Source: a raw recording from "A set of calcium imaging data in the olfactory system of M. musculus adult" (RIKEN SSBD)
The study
In vivo two-photon GCaMP imaging of the adult mouse olfactory system, from sensory neurons to mitral/tufted (M/T) cells, comparing activity during nasal airflow and during odors at several dilutions.

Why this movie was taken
It is one trial of a concentration series that also has butyric acid 1:300, 'Hex' (hexanoic acid or hexanal) 1:100 and 1:300, and a no-odor blank. Here the label 'Bua2700' is read as butyric acid 1:2700. The mouse is tracheotomized, with artificial sniffing at one cycle per 0.6 s (inferred). GCaMP3 (brighter when calcium rises) is in M/T cells, probably their dendrites in glomeruli (inferred); the mouse line is not given. Both panels show the same 509 x 24 µm strip. Top: gray fluorescence, fixed contrast. Bottom: dF/F against the mean of 48-53 s, 4 µm blur: black no change, red +30%, yellow +80%, white +150% or more, blue -25%, cyan -50%. 207 frames, 0.106 s apart, each the mean of 3 scans, cover 48.0-69.8 s of a 73 s recording. Odor onset is not recorded; about 55 s is inferred from other trials; the end is unknown. No motion or bleaching correction, so drift can mimic signal; detector offset is not subtracted.

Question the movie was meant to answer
Does fluorescence in this strip change around the presumed odor time at this dilution, and if so where, when and in which direction?

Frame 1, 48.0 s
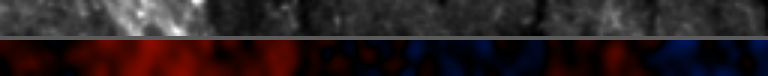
Mitral and tufted (M/T) cells are the olfactory bulb's output neurons, and this strip probably crosses several of the glomeruli where their dendritic tufts receive input. Sensory axons expressing the same odorant receptor converge on a glomerulus and release glutamate. M/T depolarization and spikes then let calcium into the tufts, where GCaMP3 reports it with a lag, while periglomerular and other interneurons restrain both input and output. Nasal airflow alone can drive this pathway, since some sensory neurons respond to mechanical stimulation, so artificial sniffing may pace the cells before any odor arrives. The trial asks whether dilute butyric acid adds excitation or inhibition to that background.

The network is now in its presumed pre-odor state, and its activity is slightly uneven. The brightest patch, about 65–70 µm across and so glomerulus-sized, contains streaky processes and sits only about 10–15% above its own 48–53 s mean, as does the tissue at the far side of the adjoining dim gap. Farther along, most neuropil lies within a few percent of its mean, with dark gaps probably marking glomerular borders or vessels. The raised calcium could reflect airflow drive or spontaneous bursting, but one frame cannot separate these from tissue movement. High resting brightness may reflect more indicator or denser dendrites rather than greater activity.

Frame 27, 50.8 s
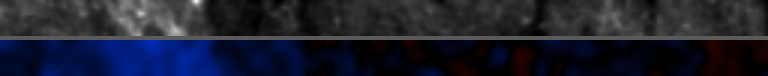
The M/T tufts cycle gently around their baseline before the presumed odor time, at the inferred sniff period. The brightest patch peaks and dips about every 0.6 s, swinging roughly 10–13% either way, and its dimmer neighbors swing with it by about 5–8%, so some 200 µm of tissue is high at 49.8 s, low at 50.1 s, high again at 50.4 s and low at 50.8 s. The raised calcium at 48.0 s was therefore one phase of a continuing rhythm.

Airflow-driven sensory input probably loads the tufts with calcium at each sniff and lets it fall between them. Mouse M/T cells locked to the sniff rhythm have been seen with a related indicator, GCaMP6f (PMC7378796). The swing nearly stops at the dark gap before the middle neuropil, which varies by only 2–3%. Tissue farther along swings again but reaches its peaks about 0.1 s later, so separate glomeruli appear to follow the airflow at their own phases, through different sensory input or local inhibition. Processes hold their positions, arguing against sideways movement, although a small depth movement with each sniff could contribute. An odor response must exceed this swing or outlast it.

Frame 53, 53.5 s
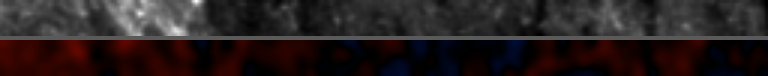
The M/T tufts are still cycling around baseline before the presumed odor time, with no sustained change. The brightest territory repeats the same 0.6 s wave throughout, peaking near +10% at 51.1, 51.6 and 52.2 s and dipping to about −10 to −14% at 51.9, 52.6 and 53.1 s. Each low lasts about 0.2 s and is followed by a full recovery, so none of them is prolonged inhibition.

A second territory, about 60 µm long between the two far dark gaps, swings by about 10% at the same period but lags by roughly 0.1 s. It is slightly raised at 51.7 s and falls to about −9% at 52.1 s while the bright patch is already rising. The neuropil between them hardly changes.

Such staggered timing argues against a uniform brightness change and suggests that glomeruli follow airflow at different phases, probably through their particular sensory input and local inhibition, although uneven tissue motion could mimic part of it.

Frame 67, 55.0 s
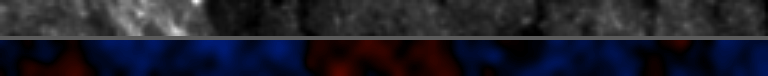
The M/T tufts show no sustained change up to the presumed odor time; the sniff-period fluctuation continues without an odor response standing out. The brightest territory runs from about −13% at 53.7 s to +12% at 54.0 s, −13% at 54.4 s, +10% at 54.6 s and −12% at 54.9 s, and is still slightly low at 55.0 s.

Each fall takes about 0.3 s and removes roughly a fifth of the fluorescence. That is brisk but possible for GCaMP3, whose signal decayed in about 0.22 s in beating heart cells (PMC4630588), if much of the resting signal is refreshed by each sniff. The steady period of 0.60 s fits a machine-driven sniff better than the mouse's own breathing or heartbeat, so airflow-driven calcium remains the likelier source, with some movement of the tissue possible.

The far territory dips to about −10% at 54.5 s as the first recovers, keeping its short lag. At 55.0 s the middle neuropil, roughly 90 µm long, is about 3% raised between dimmer neighbors, no more than its earlier peaks. Only persistence would suggest odor-evoked input there.

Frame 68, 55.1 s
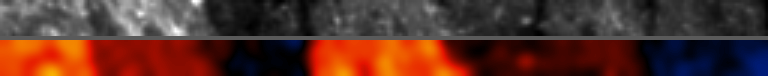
The M/T tufts in two separate territories have probably begun a strong calcium response, the first candidate for odor-evoked excitation. Within one 0.1 s step, the dimmer tissue beside the brightest patch, about 60 µm long, and the roughly 90 µm of middle neuropil both rise from near baseline to about +40–45%. That is over four times the earlier swings of the first and more than ten times those of the second, which had hardly fluctuated. The brightest patch reaches about +18%, only a little above its usual peaks, while the dark gap and the far end stay near or below their means.

The sharp borders suggest individual glomeruli, each excited by sensory axons carrying its own receptor; sensory glutamate release and M/T bursting could produce so fast a rise. A focus shift would not readily select two separated territories, though uneven motion remains possible. The dimmer neighbor, which had cycled with the brightest patch, now separates from it and is better treated as its own territory. The timing fits the presumed odor arrival, but a strong airflow-driven burst is possible until the signal proves to persist.

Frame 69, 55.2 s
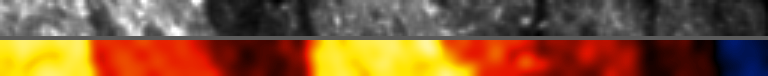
The calcium response in the M/T tufts is strengthening and spreading to neighboring tissue, which makes odor-evoked excitation more likely. The two leading territories, the dimmer tissue beside the brightest patch and the middle neuropil, double again to about +90%, many times their pre-odor swings. The gain may partly be GCaMP3 catching up with calcium already inside, as well as continuing glutamate release and M/T firing.

The brightest patch rises to about +35%, the neuropil just beyond the middle territory, near baseline 0.1 s ago, reaches about +40%, and the tissue between the two far dark gaps reaches about +20%, twice its earlier peaks. These followers may receive weaker or later sensory input, or excitation relayed from neighboring circuits; scattered light from the leaders or tissue motion could add to their signal, as in the first dim gap's roughly +10%. Only the outermost end stays slightly below its mean, so the strip did not simply brighten uniformly. Whether that end is inhibited cannot be judged at about −7%, and the response has not yet outlasted one sniff.

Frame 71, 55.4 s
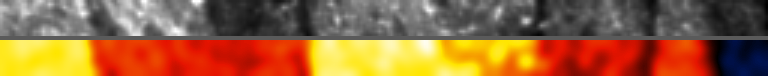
The M/T response is now recruiting later glomeruli while its leaders stop climbing. The two leading territories add only slightly, to just over +100% at 55.3 s, then level off or ease back a little. Calcium entry there has probably slowed, perhaps as the sniff's sensory input fades or periglomerular inhibition builds.

The neuropil just beyond the middle territory climbs to about +65–75%, the tissue between the two far dark gaps edges up to about +25%, and a patch about 35 µm long past the last dark gap goes from near baseline to about +35%. That last lag of 0.1–0.2 s could reflect weaker receptor activation, relayed excitation or release from inhibition; this patch also cycled late before the odor. The brightest patch peaks near +43% and slips back, so its part remains less certain. The dim gap beside it reaches about +25–35%, possibly through light scattered from active neighbors.

Only the outermost tissue, roughly 40 µm long, remains about 5% low, within its earlier swings, so inhibition is unproven. All this still fits within one sniff.

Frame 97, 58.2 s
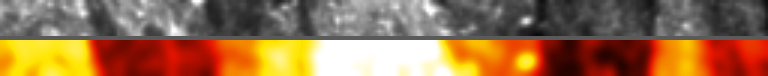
The M/T response has now lasted about 3 s, roughly five inferred sniffs, so a single airflow burst no longer explains it. In the no-odor blank of this series, only the brightest patch clearly brightens in this window, by up to about 35%, so butyric acid-evoked excitation is likely in most territories, while part of the brightest patch's response needs no odor. The middle neuropil approaches +150%, the top of the display scale, by 55.7 s and stays there, suggesting continued glutamate release and M/T firing.

The first leader instead follows each sniff, swinging between about +90–120% and +50–70%, so its sensory input is probably renewed every 0.6 s. In the dim gap, tissue next to the middle territory shows fine processes and swings with it between about +60% and +110%, so it probably responds itself rather than merely receiving scattered light.

The tissue just beyond the middle reaches about +120–130%, then declines from about 56.5 s to +60%, while the brightest patch falls from about +55% to +20%. The tissue between the far gaps peaks near +40% at 56.2 s and sinks to about +10%. Adaptation of sensory axons or growing inhibition could cause this. The outermost end climbs from about −5% to +30% over 2 s, possibly as weak input sums across sniffs.

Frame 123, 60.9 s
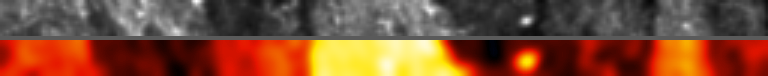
The M/T response is shrinking, but glomeruli are leaving it at different rates. The middle neuropil still carries the strongest calcium signal, easing from about +150% to +105%. The tissue just beyond it falls from about +60% nearly to baseline, and the brightest patch from about +25% to around +5%. Receptor adaptation, growing local inhibition or falling odor concentration could all reduce the drive. The unknown odor end prevents a choice, but such unequal decay argues against bleaching as the main cause.

A spot several micrometers wide in that fading tissue holds about +50–85%, so it is probably a separately driven juxtaglomerular cell body or thick dendrite. The patch past the last dark gap also persists near +50–75%.

The first leader keeps a full cycle with every sniff, from about +40% to +75–80%, so renewed sensory input still reaches it. The brightest patch cycles too, but it now peaks when the leader dips, whereas before the odor the two rose together; in the blank they stay together. Odor therefore seems to shift its timing within the sniff, which mechanical movement by the same sniff would not readily do. No territory shows sustained suppression below baseline.

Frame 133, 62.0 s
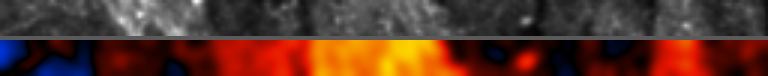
The M/T response is now collapsing in its most strongly modulated glomerulus and weakening elsewhere, probably because sensory drive is failing. The first leader makes one last rise, to about +50% at 61.1–61.2 s, then falls to about +10% by 61.7 s. The next sniff should have lifted it again at 61.7–61.8 s, yet it keeps sinking to just below baseline, with parts near −15%. Odor leaving the nose, adapted sensory axons or local inhibition could all explain the missing recovery. The other trials of this series, the blank included, also change at about 61–62 s, which favors the end of the stimulus. The undershoot does not yet exceed the pre-odor swings, so it does not show suppression.

The middle neuropil steps down with each sniff, with peaks from about +115% at 61.1 s to +95% at 61.6–61.7 s, then drops to about +60% at 62.0 s. The patch past the last dark gap and the small bright spot also fall, to about +30%. Such shared decline favors lost input, with GCaMP3 lag prolonging the signal. The brightest patch still dips while the leader peaks, keeping the opposed sniff timing it took on during the response.

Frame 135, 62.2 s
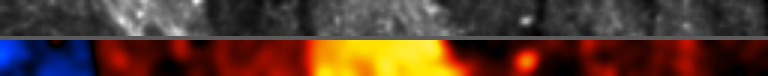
The M/T response is dividing again: the middle glomerular territory regains calcium while its neighbors keep losing it. The middle neuropil climbs from about +60% to +75% within 0.2 s, with parts near +95%, and the small bright spot rises from about +30% to +45–50%. This comes about 0.6 s after its previous upswing, so a fresh sniff probably still drives some glutamate release and M/T firing there even as the shared sensory input fades.

The first leader instead sinks from just below baseline to about −10%, with parts near −20%, although it used to rise with the middle territory at this point in the sniff. Loss of sensory drive, local inhibition or a pause in firing after strong excitation could lower its calcium, but this only matches its pre-odor lows, so it must persist to count as suppression. The responding tissue in the dim gap drops to about +15–20%, and the patch past the last dark gap falls to about +15%, on the downswing of its own later-timed rhythm.

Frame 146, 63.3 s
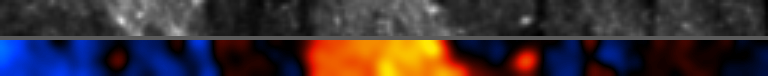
The middle glomerulus still follows the sniffs, while the first leader has settled into a calcium level below baseline. The middle M/T neuropil falls from about +75% to +45% by 62.6 s, rebounds to about +70% at 62.8 s and drops to about +40% at 63.1–63.3 s. This spacing of 0.6 s fits renewed sensory glutamate release with each sniff. Before the odor this same neuropil varied by only 2–3%, so a movement of fixed size would not explain swings this large; its calcium now depends on the sniff. The small bright spot follows the same rhythm; the patch past the last dark gap is nearly opposite, so phases differ between territories.

The first leader stays at about −15 to −17% for the last 0.7 s, below its pre-odor lows of −10%, and its own sniff rhythm has nearly vanished. Loss of the rhythm together with the mean suggests that the ongoing airflow-driven activity itself is suppressed, by weaker sensory input, local inhibition or reduced M/T firing, rather than that the image has simply dimmed. The brightest patch slips to about −14% on a sniff low, and the dim gap's response fades to about +5%.

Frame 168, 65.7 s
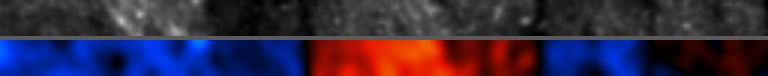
The middle M/T territory keeps a slowly waning calcium elevation, while most tissue around it settles below baseline. The middle neuropil swings with the sniff between about +55–65% and +30–35%, reaching about +30% at 65.7 s. Residual sensory input or persistent M/T firing could sustain this level, since GCaMP3 decay alone is unlikely to last so long; in other work, glutamate release in some glomeruli returns only slowly to baseline after the odor ends (PMC8059884).

The brightest patch brightens with it at 64.1 and 64.7 s, just as the patch past the last dark gap dims. These opposed phases were already hinted at by that patch's late cycle before the odor, so they probably reflect glomeruli timed differently within the sniff.

The first leader stays near −12 to −18% with little rhythm, now for over 3 s. It does not sag in the no-odor blank, which argues against bleaching and supports post-excitatory suppression. The dim gap also sinks, to about −10%, and the tissue between the far gaps to −8 to −14%. In contrast, the tissue just beyond the middle territory rises from near baseline to a sniff-paced +15–30%, and two small processes or cell bodies there grow brighter. Late reactivation or rebound could do this; similar late rises follow the other odor trials of this series but not the blank.

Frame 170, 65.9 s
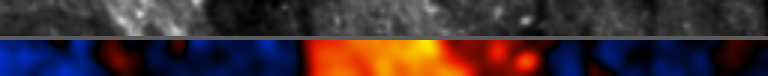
The M/T tufts are on another upswing of the sniff rhythm rather than starting a new odor response. The middle neuropil climbs from about +30% to +50%, mostly within the first 0.1 s, and the brightest patch rises from about −17% to baseline. In raw brightness both gain by roughly one-fifth. A depth movement could produce so similar a gain, but before the odor the patch swung several times more than the middle neuropil, so a fresh sniff adding glutamate and calcium to the middle glomerulus is more likely. This comes about 0.6 s after its rise at 65.2 s.

The rebound shows that the brightest patch was not steadily suppressed. The first leader recovers only a little, to about −12%, which keeps post-excitatory suppression the likelier reading there. Beyond the middle territory, the small process or cell body beside the dark gap rises from about +15% to +37%, more than its surroundings, so it probably has sniff-driven late activity of its own, though movement into focus is possible.

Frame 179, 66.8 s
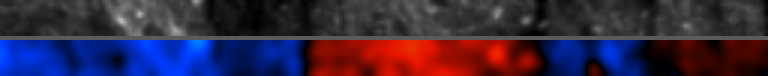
The middle M/T territory keeps a residual calcium elevation while the tissue around it cycles; no new odor response appears. Its neuropil falls from about +50% to +25% at 66.2 s, returns to about +50% at 66.4–66.5 s, then falls to about +22% at 66.8 s. Both lows stay well above baseline, so lingering sensory input or M/T firing probably continues beneath the rhythm.

The lows are 0.6 s apart, the same period kept since before the odor, which fits artificial sniffing better than free breathing. The brightest patch dips in step, to about −20%, while the patch past the last dark gap brightens slightly. The processes in the bright patch keep their positions and show no clear loss of contrast at its lows, so opposed sniff timing of different glomeruli is a better account than tilting tissue, though a small depth movement remains possible.

The first leader stays near −11 to −18% through every phase, now for over 4 s, which continues to fit suppression. Beyond the middle territory, the neuropil and two small bright structures still rise to about +30% with each sniff, slightly after the middle territory, which favors late activity there.

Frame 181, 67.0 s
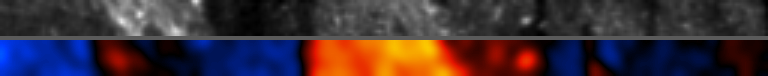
The M/T tufts are on the next upswing of the same rhythm, about 0.6 s after the previous one, and no new odor response appears. The middle neuropil climbs from about +22% to +50%, mostly in the first 0.1 s, and the brightest patch recovers from about −20% to baseline. In raw brightness the patch gains at least as much proportionally as the middle glomerulus. Both peak at the same point in the sniff while the patch past the last dark gap slips from about +5% to −5%, repeating the staggered order of these glomeruli.

Fresh sensory glutamate release probably adds calcium in the middle territory, whose rise stops at a sharp oblique border. Neuropil just beyond stays near +15%, and of its two small bright structures one dims while the other brightens. That border probably separates glomeruli with different input and timing, since tissue beyond it reaches its own peaks slightly later in the cycle; unequal tissue movement is the alternative.

The first leader again stays near −17%, barely following the rhythm, as expected if its airflow-driven activity is suppressed.

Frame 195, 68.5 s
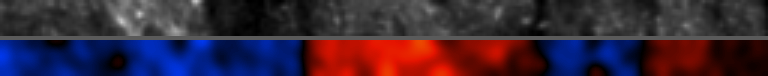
The middle M/T glomerulus is slowly losing its residual calcium while the sniff rhythm continues, with no new odor response. Successive peaks in its neuropil edge down from about +50% at 67.0 s to +45–50% at 67.6 and 68.2 s, and the lows from about +26% at 67.4 s to +23% at 68.0 s. It is still about +25% at 68.5 s, roughly 13 s after the presumed onset, so weak sensory input or continued firing probably outlasts GCaMP3 decay.

The brightest patch rises and falls in step, from about −18% at 68.0 s to slightly above baseline at 68.2–68.3 s and back to about −13%. The patch past the last dark gap moves nearly oppositely and sits around baseline to +13%, so the two glomeruli still follow the sniff at different phases.

The first leader remains about −8 to −18%. The weakly excited tissue between the two far dark gaps is similarly about 3–10% low, within its pre-odor swings, and the dim gap is about 10% low. No such lowering of the leader occurs in the no-odor blank, so suppression after excitation is the better explanation for it; the smaller lows elsewhere could be drift.

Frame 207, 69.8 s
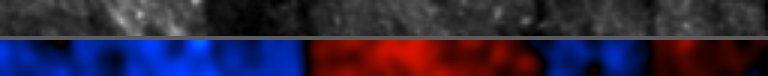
The middle M/T glomerulus is close to losing its residual calcium as the recording ends, with no new odor response. Its neuropil still peaks near +40% at 68.8 and 69.5 s, but the lows deepen to about +20% at 69.2 s and +17% at 69.8 s. Slowly failing sensory input or M/T firing probably underlies this waning. The 0.6 s rhythm is shared with the brightest patch, which falls from about +5% to −18%. That rhythm is most likely sniff-driven calcium, since it has grown in the middle glomerulus and shrunk in the first leader, though some tissue movement may add to it.

The first leader stays mostly at −6 to −14%, slightly closer to baseline than at 63–67 s. Such a partial recovery fits suppression that is wearing off, whereas bleaching would only deepen it.

Overall, several territories brighten from about 55.1 s and far outlast the baseline swings. The no-odor blank lacks this response except for a smaller rise in the brightest patch, which supports butyric acid-evoked excitation. Lasting suppression of the first leader is likely but rests on few trials.

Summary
Sensory axons release glutamate onto mitral/tufted (M/T) dendritic tufts within glomeruli, and local interneurons limit the resulting excitation. GCaMP3 reports M/T calcium with a lag. From 48 to 55.0 s the strip only cycled around baseline, by up to about 14%, with a steady 0.6 s period. This is probably airflow-driven input at each artificial sniff, perhaps with some tissue movement.

At 55.1 s two separate, glomerulus-sized territories, the first leader and the middle neuropil, rose abruptly and exceeded +100% by 55.3 s. Most neighboring territories followed within 0.1–0.2 s, and the outermost end climbed over about 2 s. The middle neuropil reached about +150%, the display limit, by 55.7 s.

Decay then differed between territories. Tissue just beyond the middle faded from about 56.5 s and was near baseline by 60.9 s, then rose again modestly from about 64 s. The first leader followed every sniff until about 61.2 s and was below baseline by 62.0 s. The middle stayed elevated, waning to lows of +17–20% by 69.8 s. Failing sensory input, receptor adaptation or inhibition could each explain the decline.

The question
The movie answers yes for increases. Fluorescence is near baseline at 55.0 s, and sharply bounded territories have risen by 55.1 s. The increase lasts about ten inferred sniffs, until about 61–62 s, and far exceeds the earlier swings. It is strongest in the middle neuropil and the first leader, with smaller or later increases in much of the strip. The no-odor blank shows only a smaller rise, up to about 35%, in the brightest patch and minor changes elsewhere, so most of the response needs odor but part of the brightest patch's does not. All trials change again at about 61–62 s, so the stimulus probably ends then.

A decrease is also likely. The first leader averages about −15% from 62.6 to 68 s, below its pre-odor lows of −10%, and largely loses its sniff rhythm. The same low follows butyric acid 1:300 but not the blank, which argues against bleaching. Lows elsewhere are smaller and less certain. Odor timing is inferred and this is a single trial at this dilution, so repeats are needed.

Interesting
First, glomeruli excited together decayed differently: the first leader lost its signal by 62 s, while the middle kept some for the remaining 8 s, and the tissue beyond it brightened again late. Similar late rises follow the other odor trials but not the blank. Receptor affinity, adaptation, lingering odor or rebound may differ between glomeruli. I am confident of the difference, not its cause. Imaging axon terminals and M/T tufts together, with logged odor timing, would show whether sensory input already diverges.

Second, the odor changed both the size and the timing of sniff-locked cycling. The first leader's cycle grew about threefold during odor and nearly vanished afterward. The brightest patch moved from in step with the leader to opposite it, and returned later; in the blank it stayed in step. Such changes are hard to get from a fixed movement and suggest that odor retimes M/T calcium within the sniff. My confidence is moderate, because depth movement was not measured. Faster imaging with a recorded sniff signal and a calcium-insensitive reference would test it.

Third, the first leader's late low is probably post-excitatory suppression. It could arise through inhibition or reduced sensory input; in other work, suppressed M/T calcium nearly always came with suppressed glutamate input (PMC8059884). My confidence is moderate. Glutamate imaging, repeated blanks and local GABA receptor block would separate these.

